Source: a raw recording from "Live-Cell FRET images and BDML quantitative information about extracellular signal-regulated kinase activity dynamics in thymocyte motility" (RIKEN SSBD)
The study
The authors use two-photon time-lapse imaging of T-lineage cells carrying a nuclear ERK biosensor (Lck-EKAREV-NLS) in lymph node, explanted thymus and thymic slices, to study ERK activity and cell motility.

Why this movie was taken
It is one of several control recordings of sorted CD8 single-positive thymocytes, without MEK inhibitor, seeded onto a living slice of unlabelled C57BL/6 thymus. The collection also has cells pretreated with the MEK inhibitor U0126, recorded on other dates. The region is medulla according to the paper and raw file name, but the archive title says cortex. Green is CFP + FRET, magenta is red-channel autofluorescence, blue is probably collagen second harmonic (channel identities inferred). Labelled thymocytes are few, smooth green discs about 5-7 µm across, and can be dim or hard to find. Most signal is inferred to be host autofluorescence: white or magenta bodies (dendritic cells according to the paper) and green specks or granular clusters. Colour and brightness do not report ERK activity. Each frame is a maximum projection of 11 planes 3 µm apart, so cells can enter or leave in depth; drift is uncorrected. Field 127 µm wide; 60 frames, about 30.5 s apart, 0 to 30.0 min.

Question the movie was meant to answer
How do CD8 single-positive thymocytes without MEK inhibitor move, if at all, within the thymic slice?

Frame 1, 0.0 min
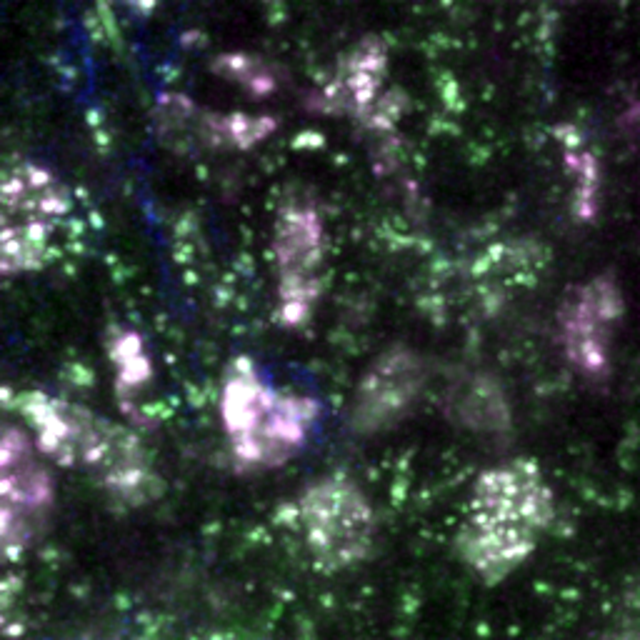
The thymic slice is a living host stroma into which a few sorted CD8 single-positive thymocytes have been seeded. In the medulla, the region this probably is, late-stage thymocytes normally crawl by actomyosin-driven amoeboid motion. Other work shows chemokine receptors such as CCR7 and CCR4 guiding thymocytes into the medulla (PMC10325719), and thymocytes slowing when antigen there triggers their receptors (PMC6525199). TCR and chemokine signals both feed into ERK. The study asks how ERK activity relates to that crawling, and these cells, with MEK left uninhibited, give the baseline. The nuclear biosensor would show each one as a smooth disc, reporting the nucleus rather than the whole cell outline.

At the start the host tissue dominates. Large bodies, roughly 10-25 µm long and packed with bright granules, are dendritic cells according to the paper; their granules are probably lysosomes holding lipofuscin or digested debris. Macrophages would look similar, and the medulla has its own population of them (PMC9754631). Smaller granules lie scattered between them, probably in other stromal cells, and a thin collagen strand may mark a vessel or septum. Near the border farthest from the collagen, a chain of bright granules stands about 30 µm from the brightest granule of an elongated cell, perhaps filling a thin process. The dark gaps are probably filled with unlabelled host thymocytes. I cannot confidently identify a seeded thymocyte: the compact patch beside the elongated granular cell is about the right size but looks clumped, and motility cannot be judged from one frame.

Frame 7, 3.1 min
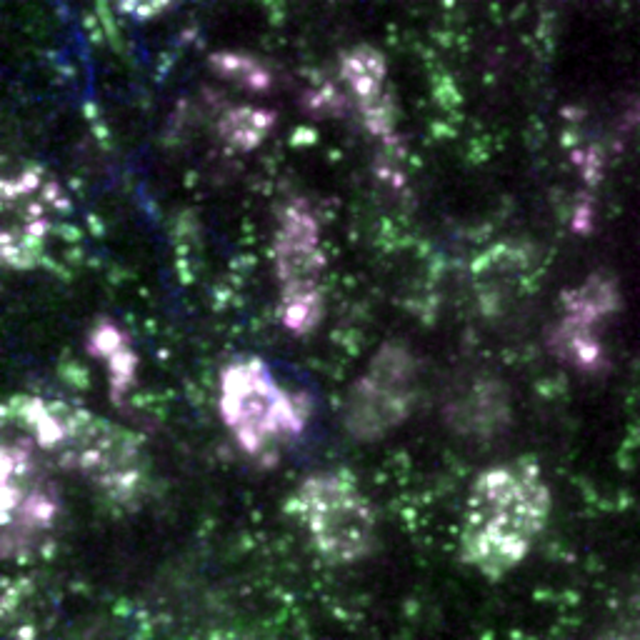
A small granule-laden host cell, probably a dendritic cell or macrophage, is the clearest mover; no smooth disc yet qualifies as a seeded CD8 thymocyte. The cell first pushes out a pale, granule-free front away from the larger bright cell. The front changes from blunt to tapered, and its bright granules then shift 4-5 µm toward it, trailing a thin, dim rear. Nearby granules barely shift, so drift cannot explain this. The sequence suits actin-driven protrusion followed by myosin contraction carrying the organelles forward, though neither is labelled here.

Near the opposite border, the chain of bright granules breaks at about 1.0 min, and its lowest member moves about 2.5 µm toward the elongated cell below, perhaps because a thin process is pulling apart or retracting. A faint patch beside it at 1.0-2.5 min is uneven and gives way to specks, so it is a poor thymocyte candidate.

The other large bodies mostly hold their ground while their granules rearrange. The bright cell beside the collagen signal now has a darker centre ringed by granules, possibly its nucleus or a vacuole, or just granules moving in depth. Living phagocytes normally shuttle lysosomes along microtubules like this. The compact patch beside the moving cell stays put and clumped, which weakens it as a thymocyte candidate. Thymocyte motility is still unmeasured.

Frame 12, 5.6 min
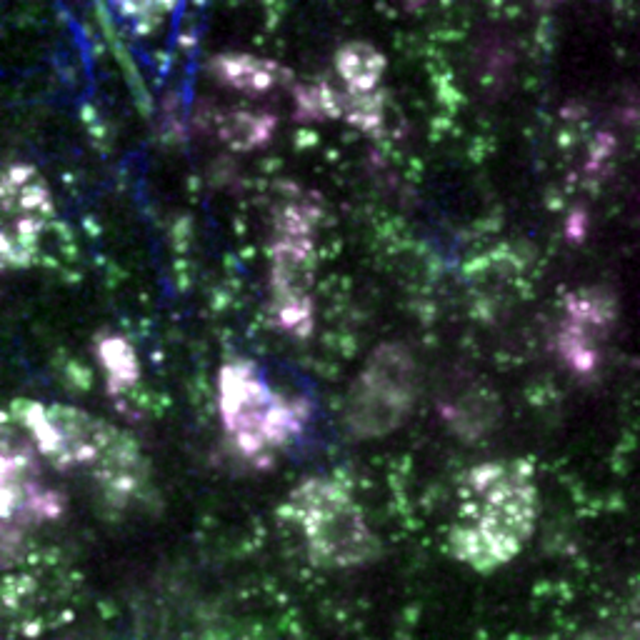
The small granule-laden host cell stops advancing and draws itself in. Its leading granule shifts back about 3 µm toward the cell body, while the thin rear thickens and shortens, so the stretched chain of granules becomes one compact block. Neighbouring specks do not follow, which argues against drift. The likely cause is loss of front adhesion or protrusion while actomyosin keeps contracting, so the earlier advance looks more like probing than sustained migration.

The collagen strands and a rod-like fibre beside them appear to lengthen, but probably because the slice shifted in depth; matrix would not normally assemble this far in 2.5 minutes. That shift could also explain the fading granule trail below the upper paired bodies. The bright cell beside the collagen loses its dark centre, so that was probably a gap between granules or a change of depth rather than a stable nucleus.

I see no convincing smooth 5-7 µm disc, so CD8 thymocyte motility remains unmeasured.

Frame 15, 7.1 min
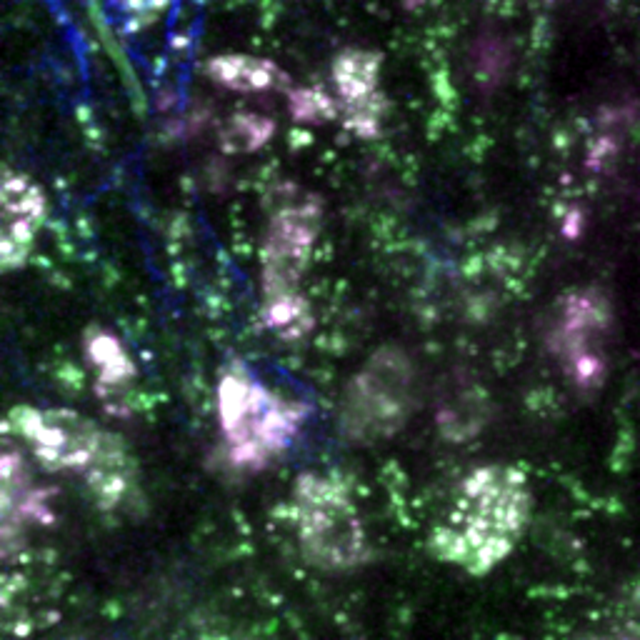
The seeded CD8 thymocytes remain unmeasured, while the resident phagocytes reshape and rearrange their contents without migrating. Most of the field, including fibres and loose specks, moves together by about 1 µm, so this shared shift is slice drift, not crawling. Once it is discounted, the small granule-laden cell advances by only about 1 µm, although a pale tip reappears ahead of its bright leading granules and dim granules still trail behind. It is probably probing again after its retraction, as actin extends the edge before organelles follow.

The larger bright cell beside the collagen shows a similar granule-free margin above and below its packed granules, giving it a more triangular outline. In the upper pair, the rounded, ringed body loses its clear outline as its granules regroup. Lysosome transport could explain this. Collagen brightness hardly changes over this interval, so a large depth shift is less likely than before, though movement between planes could still mimic it.

The pale bodies without bright granules are about 10-14 µm across, too large for the expected thymocyte nuclei.

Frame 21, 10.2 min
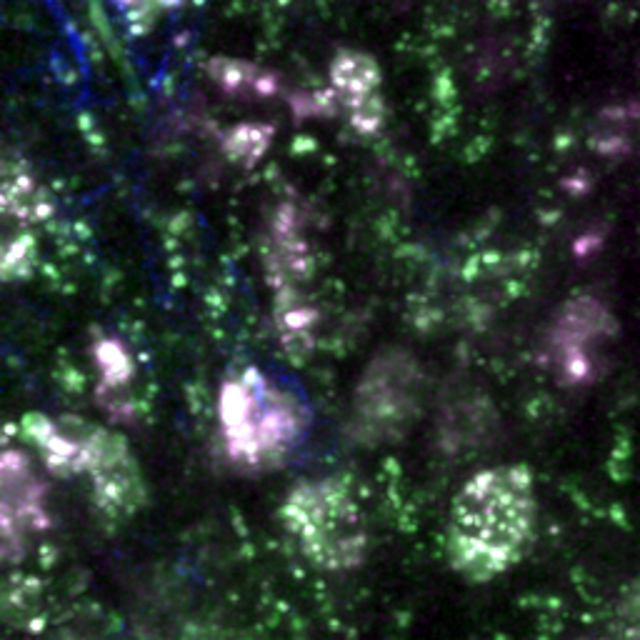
Several resident phagocytes reshape in place while the seeded CD8 thymocytes stay unmeasured: no smooth 5-7 µm disc appears. The large granular cell low in the field draws in its broad lower lobe, and that side retreats about 3 µm while the opposite edge hardly moves. It ends as a smoother oval, probably because actomyosin tension pulled the lobe back after its adhesions released. The cell beside the collagen also rounds up late, so its triangular outline was temporary.

Organelles move in bursts. The bright granule at the end of the central elongated cell rests until about 8.1 min, then shifts roughly 3 µm while nearby specks barely move. Near the opposite border, the lowest granule of the broken chain jumps about 2.5 µm between 9.2 and 9.7 min, which leaves it about 6 µm nearer the elongated cell below than at the start. Microtubule motors could do this, but repeated steps in one direction also suit retraction of a thin process, or an unseen cell body carrying the granule. The left-border phagocyte's granules separate into two groups. Collagen and some pale bodies fade, so depth change may contribute.

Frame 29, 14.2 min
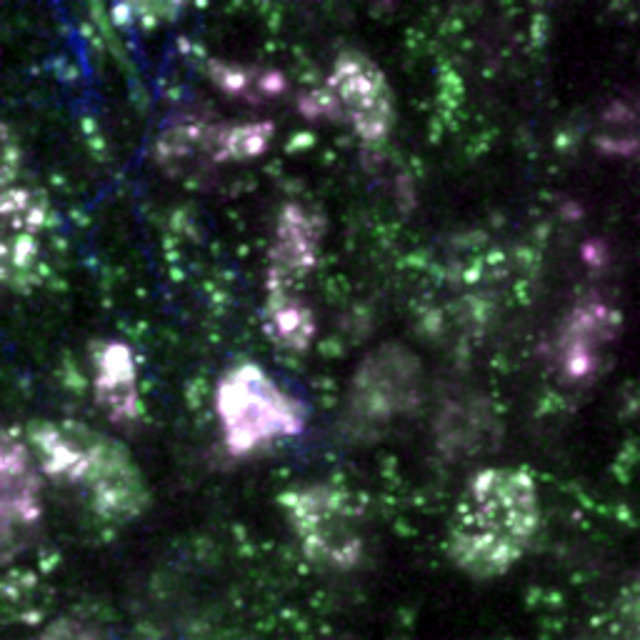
The resident phagocytes keep remodelling without net migration, and no smooth 5-7 µm disc appears, so CD8 thymocyte motility is still unmeasured. The bright cell beside the collagen narrows into an upright oval by 12.2 min. By 13.7 min it fills a side corner with bright granules and is triangular again, so that shape recurs. Probably actin protrusion and cortical contraction alternate, with organelles packing into the new corner. The small granule-laden cell again shows a pale tip at 12.2-12.7 min, then loses it and straightens. Its brightest granule has slipped back nearly 2 µm from that tip by 14.2 min, supporting probing rather than crawling.

The bright granule at the end of the central elongated cell gives up its earlier advance, returning about 2.5 µm by 13.7 min, so organelle or process movement there is back-and-forth. The granule near the opposite border instead continues about 2 µm in the same general direction.

Near the upper collagen, the granular cell gains a second granular lobe on the collagen side from about 12.7 min. It may be extending, or a neighbour may be rising into the imaged depth, since the lobe brightens in place rather than advancing. The low oval cell does not regrow its lower lobe, while its neighbour shows a clear dark centre, perhaps a nucleus or a depth change.

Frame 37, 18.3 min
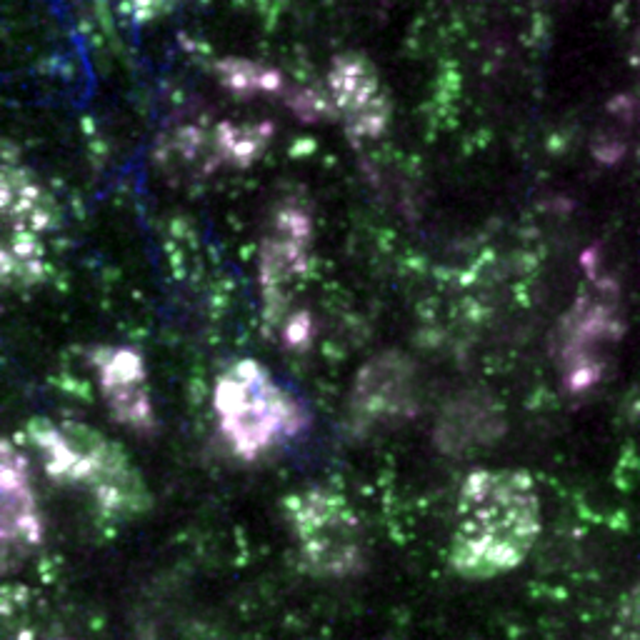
Near the far border, the elongated cell reaches out to the isolated granule above it: from about 15.3 min a thin column of dim granules links the two, and the granule stops approaching while the link is present. The cell has probably extended a process to it, or the granule lay at the tip of a dim process all along; granules filling the link would look the same.

In the central elongated cell, the bright end granule moves about 2.5 µm away from the granule column beyond the small shared drift. Its halo of dim granules disappears, while a pale, granule-free lobe becomes clear beside it from 15.8 min. Organelle transport could separate them this way, but the granule may instead sit in a neighbouring cell or a thin process.

The small granule-laden cell again extends a pale front away from the larger bright cell. This one persists from 15.8 min, but its brightest granule shifts about 2 µm the opposite way, so protrusion is uncoupled from cell-body advance. The larger cell rounds up again as granules leave its side corner. In the low oval cell, granules gather along the lower margin while its outline holds, suggesting internal transport, though depth change could contribute. Its neighbour's dark centre fills in, so that gap was not lasting.

A faint, even body about 5-6 µm across shows against the rod-like fibre from about 15-16 min and stays there. Its size and smoothness suit a thymocyte nucleus, but it is so dim that it may be host tissue. Thymocyte motility therefore remains unmeasured.

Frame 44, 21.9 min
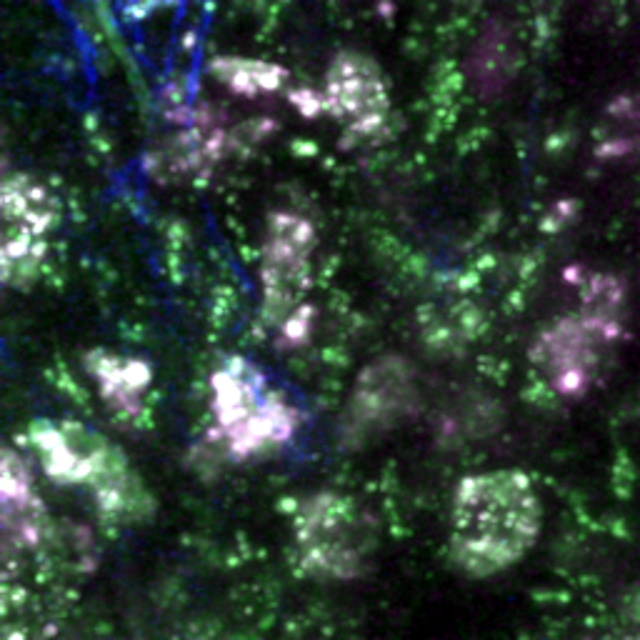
The resident phagocytes keep changing shape without clear migration, and no CD8 thymocyte can be identified with confidence. The elongated cell near the opposite border compacts and broadens: the granule at its upper end moves gradually about 5 µm, inward and sideways, while its lower body widens on the side facing the field centre. Nearby bright specks barely shift, so slice drift does not explain this. The granular link between them disappears as the gap closes. Actomyosin contraction could be drawing in a process, though granule transport would look similar.

The small granule-laden cell shortens as its tail draws in, and granules now occupy the formerly pale front. Its brightest granule shifts about 3 µm the opposite way, so the cell is spreading sideways rather than advancing. The larger bright cell gains a pale, granule-free lobe that reaches about 3-5 µm farther out at its lower margin, probably a new protrusion, or a paler neighbour coming into view.

From about 20.3 min, collagen strands strengthen as one pale body fades and new granular patches appear, which suggests a depth shift. That shift could explain the brightening and fading in the upper cells. The faint, even body beside the rod-like fibre becomes clearer as the collagen does, yet moves by well under 1 µm. If it is a thymocyte it is stationary, but it could equally be host tissue.

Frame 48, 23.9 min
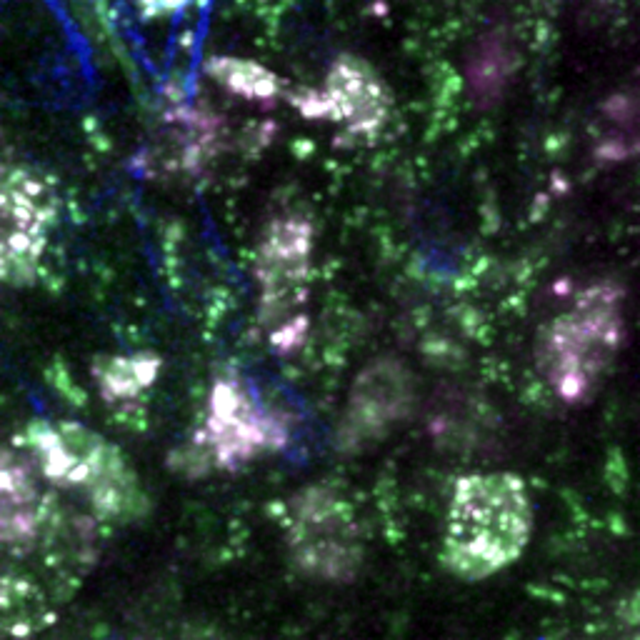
The larger bright phagocyte is now the clearest remodeller, while no CD8 thymocyte can be confidently identified, so thymocyte motility stays unmeasured. Its pale lower lobe extends about 1-3 µm farther along its far edge, beyond the roughly 0.5-1 µm slice drift, supporting the protrusion suspected earlier. Its bright granules stay behind, so the cell has probably pushed out actin-rich, organelle-poor cytoplasm without moving its body.

Near the opposite border, a small granule pair separates and moves upward about 4-5 µm, mostly between 22.9 and 23.4 min, while a neighbouring speck hardly shifts. Motor transport in a thin process or movement of an unseen cell could explain this. The elongated cell below continues compacting, its two lobes merging into one oval, and the separate granule at its upper end closes in by another 3 µm or so.

In the upper pair, the small granular patch stretches into a bridge between the bodies, perhaps a contact process, though overlap in depth could look the same. A pale body shows a dark centre, probably its nucleus, fitting a host cell. The faint, even body beside the rod-like fibre holds its place but dims by 23.9 min.

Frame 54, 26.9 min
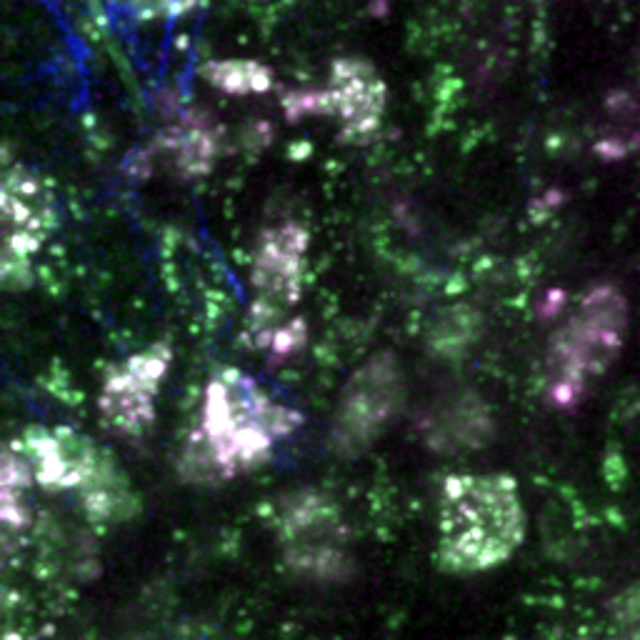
The small granule-laden phagocyte is repolarizing, while no smooth 5-7 µm disc can be confidently called a CD8 thymocyte, so thymocyte motility stays unmeasured. A granule-bearing tip appears on the side opposite its earlier pale front by 24.4 min. It then lengthens, mainly after 25.4 min, to about 3-4 µm once the leftward slice drift is discounted. The brightest granule, which had been moving toward this side since about 10 min, follows by 2-3 µm, but lower granules remain behind, so the cell stretches while its centre shifts by only about 2 µm. Probably a new actin-driven front pulls organelles along while the rear stays adherent.

The larger bright phagocyte's pale lower lobe blunts at its outer tip but stays extended. Granules fill in beside it and a pointed corner grows on the opposite side, so this cell is still remodelling in place.

Near the far border, the separated granule pair draws together again, mostly by 25.4 min, favouring back-and-forth transport. The upper bridge now shows a gap from one body, weakening the contact-process reading. Two pale bodies emerge as a nearby collagen patch fades, probably through depth shift; at 10-13 µm, they are too large for thymocyte nuclei.

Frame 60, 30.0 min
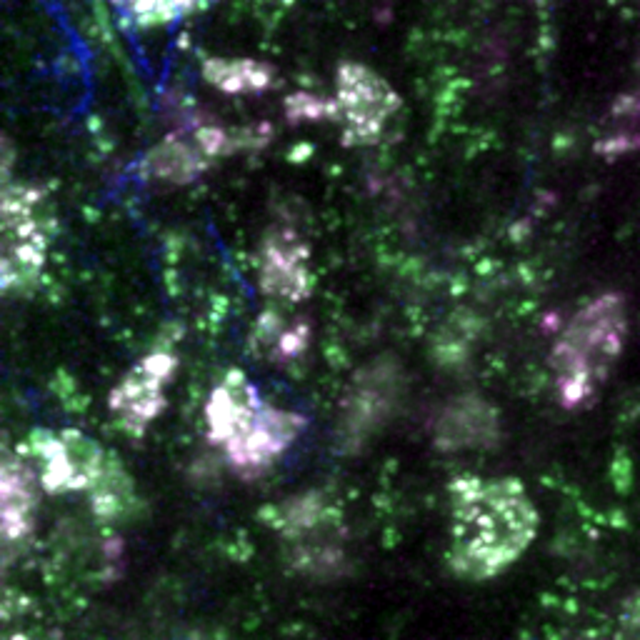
The small granule-laden phagocyte continues to polarize along the axis it adopted earlier. It narrows into a spindle as its rear flank draws in, and from about 28.5 min its dim, granule-poor tip extends roughly 4 µm beyond the slight slice drift. Its brightest granule advances only about 1 µm, so protrusion outruns cell-body movement, probably with actin pushing the front and actomyosin squeezing the body.

The larger bright phagocyte's pale lower lobe stays visible until 29.5 min before fading. It may be a long-lived protrusion or a separate, deeper cell. Beside the collagen, a ringed pale body with a granular extension emerges as the fibres change, which suggests depth shift as much as reshaping.

Near the far border, the separate granule moves about 4 µm farther along the elongated cell, mostly after 29 min. It has now travelled about 19 µm since the start, beyond drift, almost always toward this cell and then along its flank. That persistence favours a retracting process or a small host cell moving in over random organelle jitter.

The recording ends without a convincing CD8 thymocyte. Host phagocytes remain active, but thymocyte motility is unmeasured, not shown to be absent.

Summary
The thymic slice is a living stroma in which resident phagocytes, dendritic cells according to the paper but possibly macrophages, mostly hold their places while remodelling their edges and granules. The granules are probably lysosomes. No convincing seeded CD8 thymocyte appeared.

The small granule-laden cell was the most active cell. It advanced by 3.1 min, retracted by 5.6 min, then extended pale fronts on the same side at intervals. From about 10 min its brightest granule nevertheless moved the other way, at roughly 0.5 µm/min. The cell spread sideways by 21.9 min, put out a new tip on the opposite side from 24.4 min and became a spindle by 30.0 min. Allowing for drift, its centre ended roughly 4-5 µm from its start and its brightest granule about 7 µm, so weak net movement is likely. Its protrusions often ran ahead of its granules, probably because actin extended the edge before actomyosin contraction moved the body.

The longest journey was that of a bright granule near the far border. It left a breaking granule chain at about 1 min and travelled about 19 µm in 30 min toward the elongated cell and then along its flank. A granular link joined the two at about 15-18 min, after which the cell compacted into an oval by 23.9 min. The bright cell beside the collagen alternated between rounded and triangular. The low oval cell drew in a lobe by 10.2 min, then shortened gradually from about 24 × 16 to 21 × 18 µm. Changing collagen signal indicates depth shifts, which could mimic some of this remodelling.

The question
This movie does not answer how uninhibited CD8 single-positive thymocytes move. Across the frames from 0.0 to 30.0 min, I could not confidently identify a smooth 5-7 µm nuclear disc, so no reliable track, speed or pausing pattern can be given. The nearest candidate is a faint, even body about 5-6 µm across beside the rod-like fibre, visible from about 15 min and clearest at 19-23 min. It stayed within about 1 µm of its place, but it is very dim, brightens with the collagen and may be host tissue, so one stationary thymocyte is possible but not shown. The compact patch at 0.0 min stayed clumped, and the pale bodies at 7.1 and 26.9 min were about 10-14 µm across, too large for the expected nuclei. Thymocytes may have been absent from this field, outside the imaged depth, or hidden by autofluorescence. Their motility is therefore unmeasured, not absent. Host-cell movement cannot stand in for it, and this movie alone supports no conclusion about MEK or ERK.

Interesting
1. The small phagocyte switched its protruding side, from pale fronts up to about 21 min to an opposite, granule-bearing tip after 24.4 min, while its brightest granule had already reversed near 10 min. It may be sampling its surroundings or chasing local cues such as dying cells. I am fairly confident of the reversal but not of its cause. Label actin and apoptotic cells, and test Arp2/3 or myosin inhibitors.

2. One far-border granule moved about 19 µm almost steadily in one direction, while others hopped 3-5 µm and came back, as at 8.1-13.7 and 22.9-25.4 min. The steady path could be a retracting process, a small host cell or debris being gathered in; the hops suit microtubule transport of lysosomes. The movement is clear, its cause is not. Combine LysoTracker and a membrane label with fast volumetric imaging, then add nocodazole.

3. The low oval cell drew in a lobe by 10.2 min and grew steadily more compact to 30.0 min. It may have lost adhesion, become quiescent after engulfment, or suffered from slicing or light. The shape change is fairly clear; its meaning is not. Use viability and macrophage or dendritic markers, and vary laser dose.

